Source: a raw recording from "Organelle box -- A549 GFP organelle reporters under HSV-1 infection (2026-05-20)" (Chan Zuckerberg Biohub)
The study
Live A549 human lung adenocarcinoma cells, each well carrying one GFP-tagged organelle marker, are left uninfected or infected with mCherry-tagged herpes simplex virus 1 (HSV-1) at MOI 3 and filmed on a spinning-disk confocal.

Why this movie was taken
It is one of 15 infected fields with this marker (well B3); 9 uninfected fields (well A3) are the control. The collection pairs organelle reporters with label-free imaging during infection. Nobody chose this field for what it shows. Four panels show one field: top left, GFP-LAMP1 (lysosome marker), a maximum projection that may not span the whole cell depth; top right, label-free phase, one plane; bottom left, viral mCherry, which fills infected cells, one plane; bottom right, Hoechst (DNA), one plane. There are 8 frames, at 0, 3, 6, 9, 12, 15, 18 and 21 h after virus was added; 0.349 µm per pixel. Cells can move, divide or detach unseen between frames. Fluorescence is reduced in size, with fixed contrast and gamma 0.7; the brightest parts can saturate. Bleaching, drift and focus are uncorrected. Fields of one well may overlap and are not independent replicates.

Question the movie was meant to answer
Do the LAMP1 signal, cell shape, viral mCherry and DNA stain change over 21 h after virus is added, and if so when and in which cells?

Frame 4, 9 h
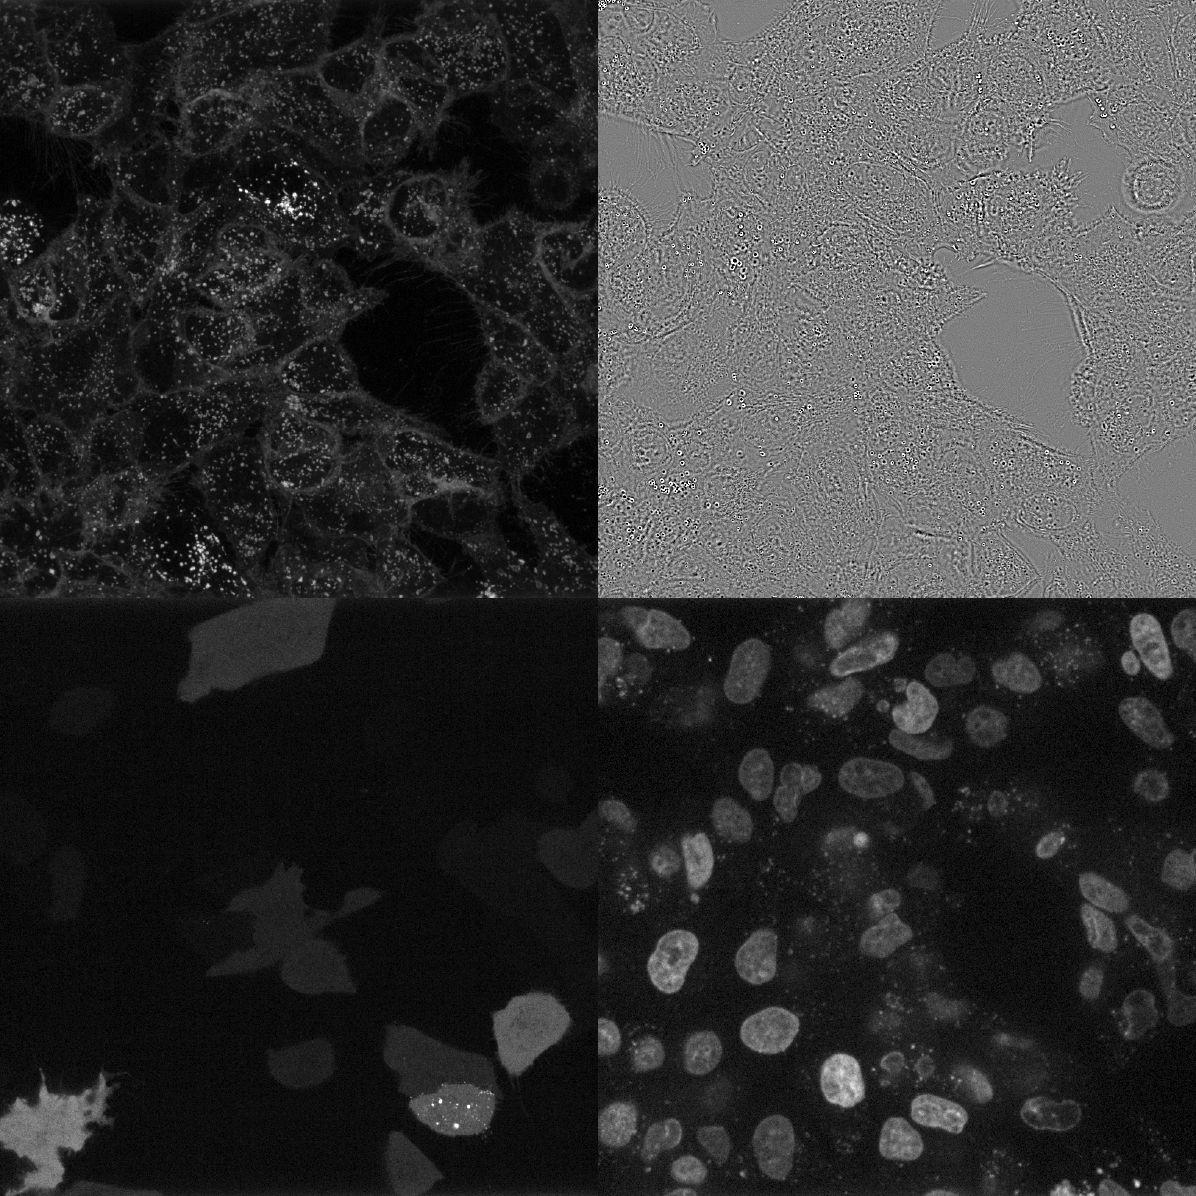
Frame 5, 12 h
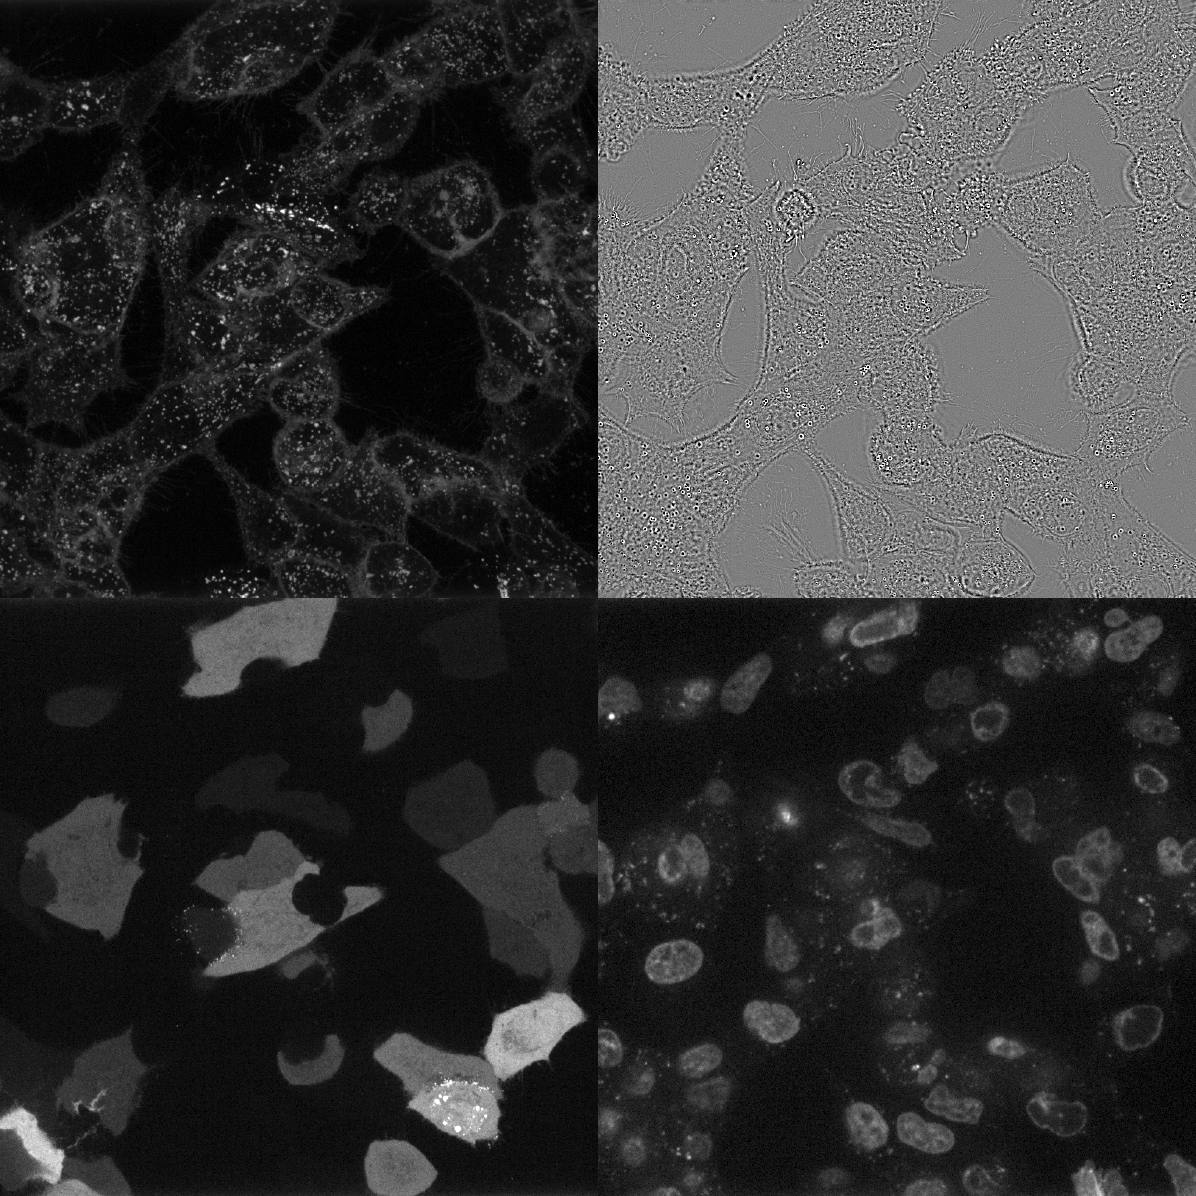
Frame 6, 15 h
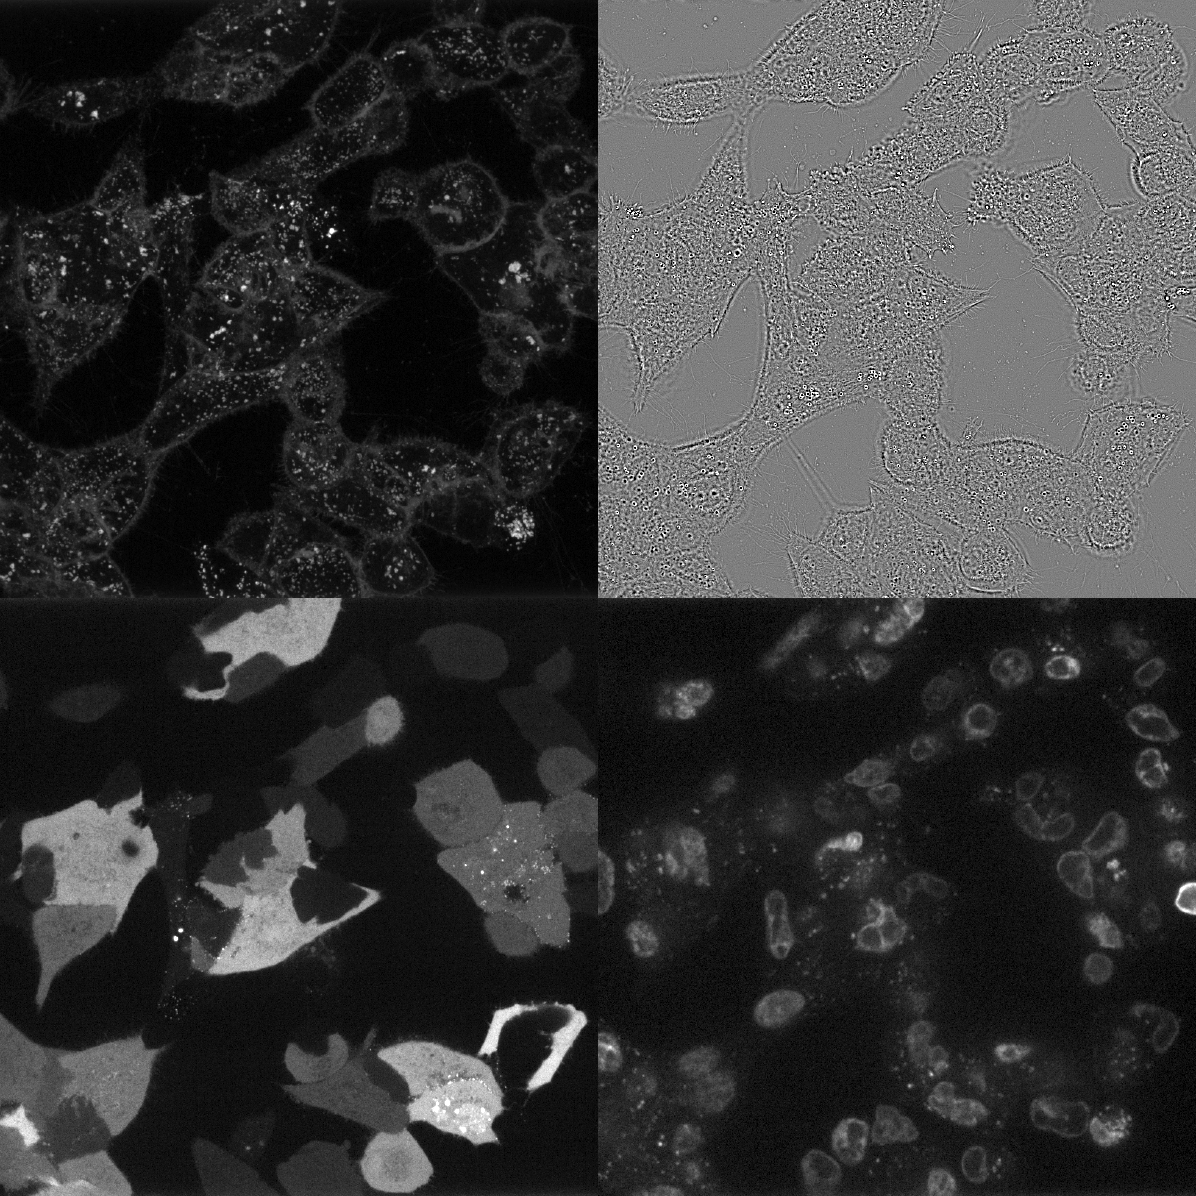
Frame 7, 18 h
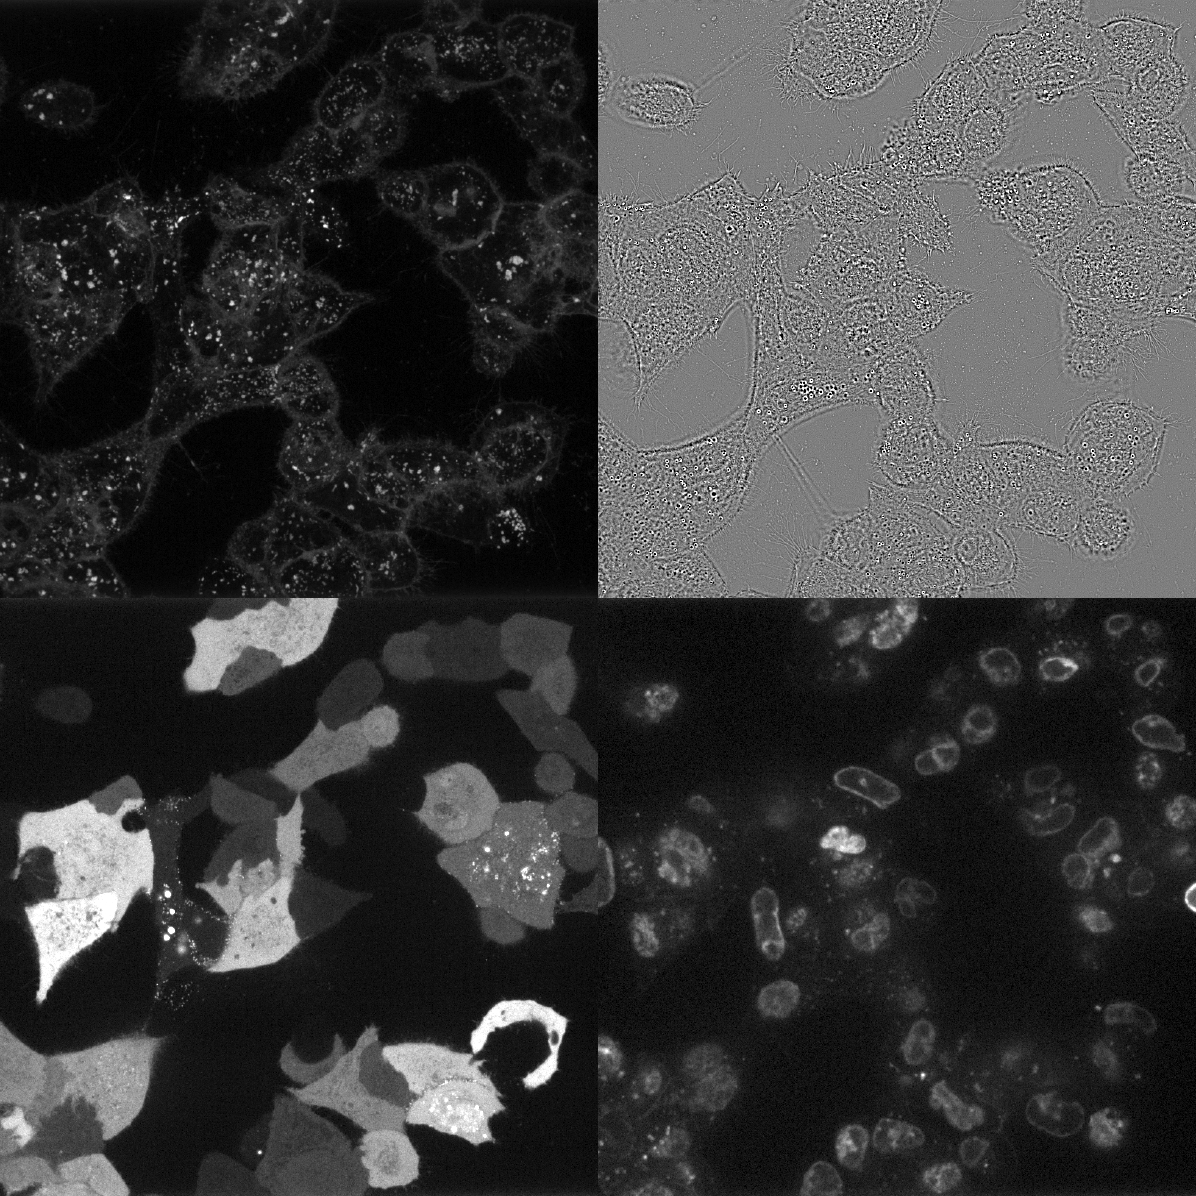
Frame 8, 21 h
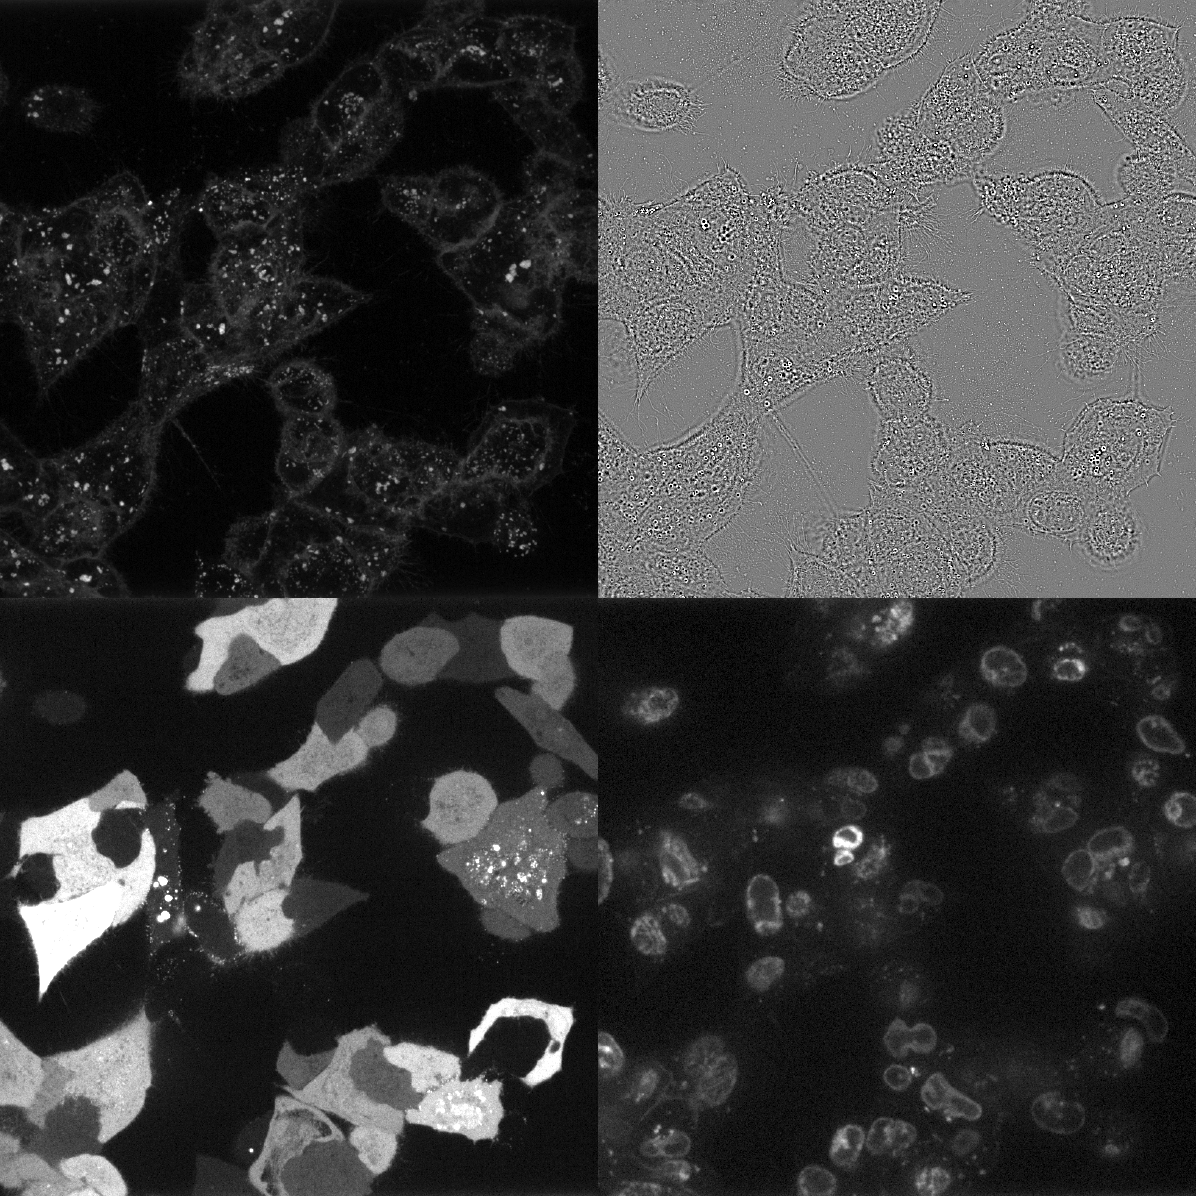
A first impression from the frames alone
A filled infected cell becomes a near-saturated arch with a crescent nucleus around a LAMP1-outlined, puncta-filled neighbour. Seen: the cell is a filled polygon at 12 h and an open arch by 15 h, and it keeps that form to 21 h without dimming. Its rimmed nucleus is bent along the dark oval, which LAMP1 outlines as a whole cell. Established: a crescent nucleus pressed aside by a rounded inner cell is typical of cell-in-cell structures such as entosis, where the more deformable cell is the outer one. Inference: infection may soften or relax this cell so that a stiffer, mCherry-dark neighbour pushes in. The reporter stays bright as the footprint shrinks, so its cytoplasm was probably displaced rather than leaked. Simple overlap in a single plane remains a strong alternative.

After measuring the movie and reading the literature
Infected cell bent around a rounded neighbour
Between 12 and 15 hours after virus was added, one bright infected lung cell changed from a filled patch to an arch with a bent nucleus, partly wrapped around a neighbour without viral signal; full enclosure was not seen, and whether infection caused it is untested.

Two tests this claim needs cannot be run on the movie: z-sections for enclosure, and a cytoplasmic marker in uninfected cells for an effect of infection. What follows concerns one cell.

That cell's change of shape is real. It is a filled patch of mCherry at 9 and 12 h (525 and 551 µm², solidity 0.96 and 0.90). By 15 h it is an arch (solidity 0.39), and it remains one at 18 and 21 h. Its nucleus, broad at 12 h (about 21 x 16 µm), becomes a narrow curved band along the inner edge (about 22 x 9 µm at 18 h). Frame shifts are 0-2 px.

What fills the arch is another cell. The dark oval has virtually no mCherry, but a LAMP1 outline, about nine LAMP1 puncta per 100 µm², and its own Hoechst body. Its origin is inferred: an elongated mCherry-dark neighbour has left its ground by 15 h, when the oval appears, but a second rounded cell appears too.

Is it cell-in-cell? The crescent nucleus is the recognised sign, but in those structures the inner cell is fully enclosed. Here about 70-79% of directions are covered at moderate thresholds, less at strict ones, and the arch is open in every frame. LAMP1 is shown as a maximum projection and also marks ordinary cell surfaces, so an entotic vacuole cannot be claimed. I favour partial wrapping around a wedged neighbour (55%).

Several measurements pull towards simple overlap (27%). The outer outline does not shrink (612 to 588-726 µm²), and in-plane mCherry falls 38% at 15 h and then recovers, as if cytoplasm had moved out of the plane. The bent nucleus is the main evidence against overlap alone. Steady brightness is not special: the adjacent infected cell brightens almost identically, and up to 22% of arch pixels saturate.

The event is 1 among about 104 mCherry-positive nuclei in four infected fields. Dents around dark neighbours with at least 70% coverage occur twice more in this field and in two of three other infected fields, some more complete than this one, yet none with a clear crescent nucleus. One other dent reopened by 18 h. The bent-nucleus count (43 of 550 infected, 10 of 268 control) was too contaminated to compare.

That infection softened the cell is untested. Entosis with crescent nuclei is published in uninfected adherent cells, and squeezing of softer infected cells in bacterial infection. No HSV-1 example was found, but one incompletely enclosed event does not establish one. The archive's GFP and phase stacks would be the first check.

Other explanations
1. SIMPLE OVERLAP above or below a thinned cell (about 27%). For: single plane; crowded, retracting cells; unchanged outer outline and temporary 38% drop of in-plane signal. Against: the nucleus itself narrows from about 16 to 9-10 µm and bends along the oval in two measured frames.
2. TRUE CELL-IN-CELL / ENTOSIS, complete enclosure (about 13%). For: crescent nucleus at the periphery and rounded inner cell. Against: 21-31% of directions are open even at moderate thresholds; LAMP1 also marks ordinary cell surfaces here; the inner cell shows no digestion by 21 h. A single plane could miss closure above or below.
3. VACUOLE, hole or bleb (about 3%). Against: puncta and a separate Hoechst body inside. The LAMP1 panel is a maximum projection, so some puncta could belong to a thin layer of the outer cell above or below.
4. DRIFT, focus or display artefact (about 2%). Against: 0-2 px shifts; the adjacent cell brightens normally. Saturation affects late brightness, not the outline, which is already present at 15 h with almost no saturation.

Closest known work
Nearest: PMC5624876 (passages opened): entosis in adherent A431 and MCF7 at a steady 1.5-2%; outer nucleus crescent and pushed to the periphery, rounded inner cell in a vacuole. Same: bent nucleus, rounded inner cell, adherent epithelial cancer cells. Differs: enclosure shown by electron microscopy, no virus. Left as new: only the setting, a single incompletely enclosed example in an HSV-1-infected A549 culture.
PMC10787830 (passages opened): entosis in liver cancer cells (1-3% in normal culture), crescent nuclei, LAMP1 recruited to the entotic vacuole. Differs: complete internalisation, no virus.
PMC9257086 (passages opened): stiffer uninfected cells squeeze softer Listeria-infected cells. Same idea of mechanical asymmetry. Differs: bacterium, collective extrusion, mechanics measured and modelled.
PMC8534218 (passages opened): cell-in-cell classification; inner cell 'surrounded entirely' by a vacuole; cites EBV 'in-cell infection' of epithelial cells through cell-in-cell structures with B cells. Differs: other herpesvirus, mixed cell types.
PMC10907354 (passages opened): review; difference in deformability is part of entosis.
PMC12524069 (abstract only): stiffer inner, softer outer cell.
No HSV-1 cell-in-cell report appeared in ten searches.

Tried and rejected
Automated search for dark, LAMP1-positive bites: it found the target at 18-21 h but missed it at 15 h, and many hits were background gaps or flat cell borders; used only to locate cases, not as a rate.
Eight other dents placed by eye were measured: six reach at least 0.5 coverage; one in B_3_9 reaches only 0.49, and one in B_3_2 was never dark enough, so both were dropped.
Automated bent-nucleus count: frames 5-8, infected 43 of 550 segmented nuclei, control 10 of 268. It caught the target at 15 and 18 h but missed it at 21 h; most tiles were touching or badly segmented nuclei and controls included bean-shaped ones. The apparent excess is not used.
First area measurement merged neighbours at 12 h and split the arch at 15 h; replaced by checks.
An earlier statement that no other dent was as complete as this one is wrong: coverage reaches 0.91, 0.89 and 0.80 in others.
LAMP1 phase correlation at 6 h gave a nonsense shift; phase-panel registration was 0-2 px.

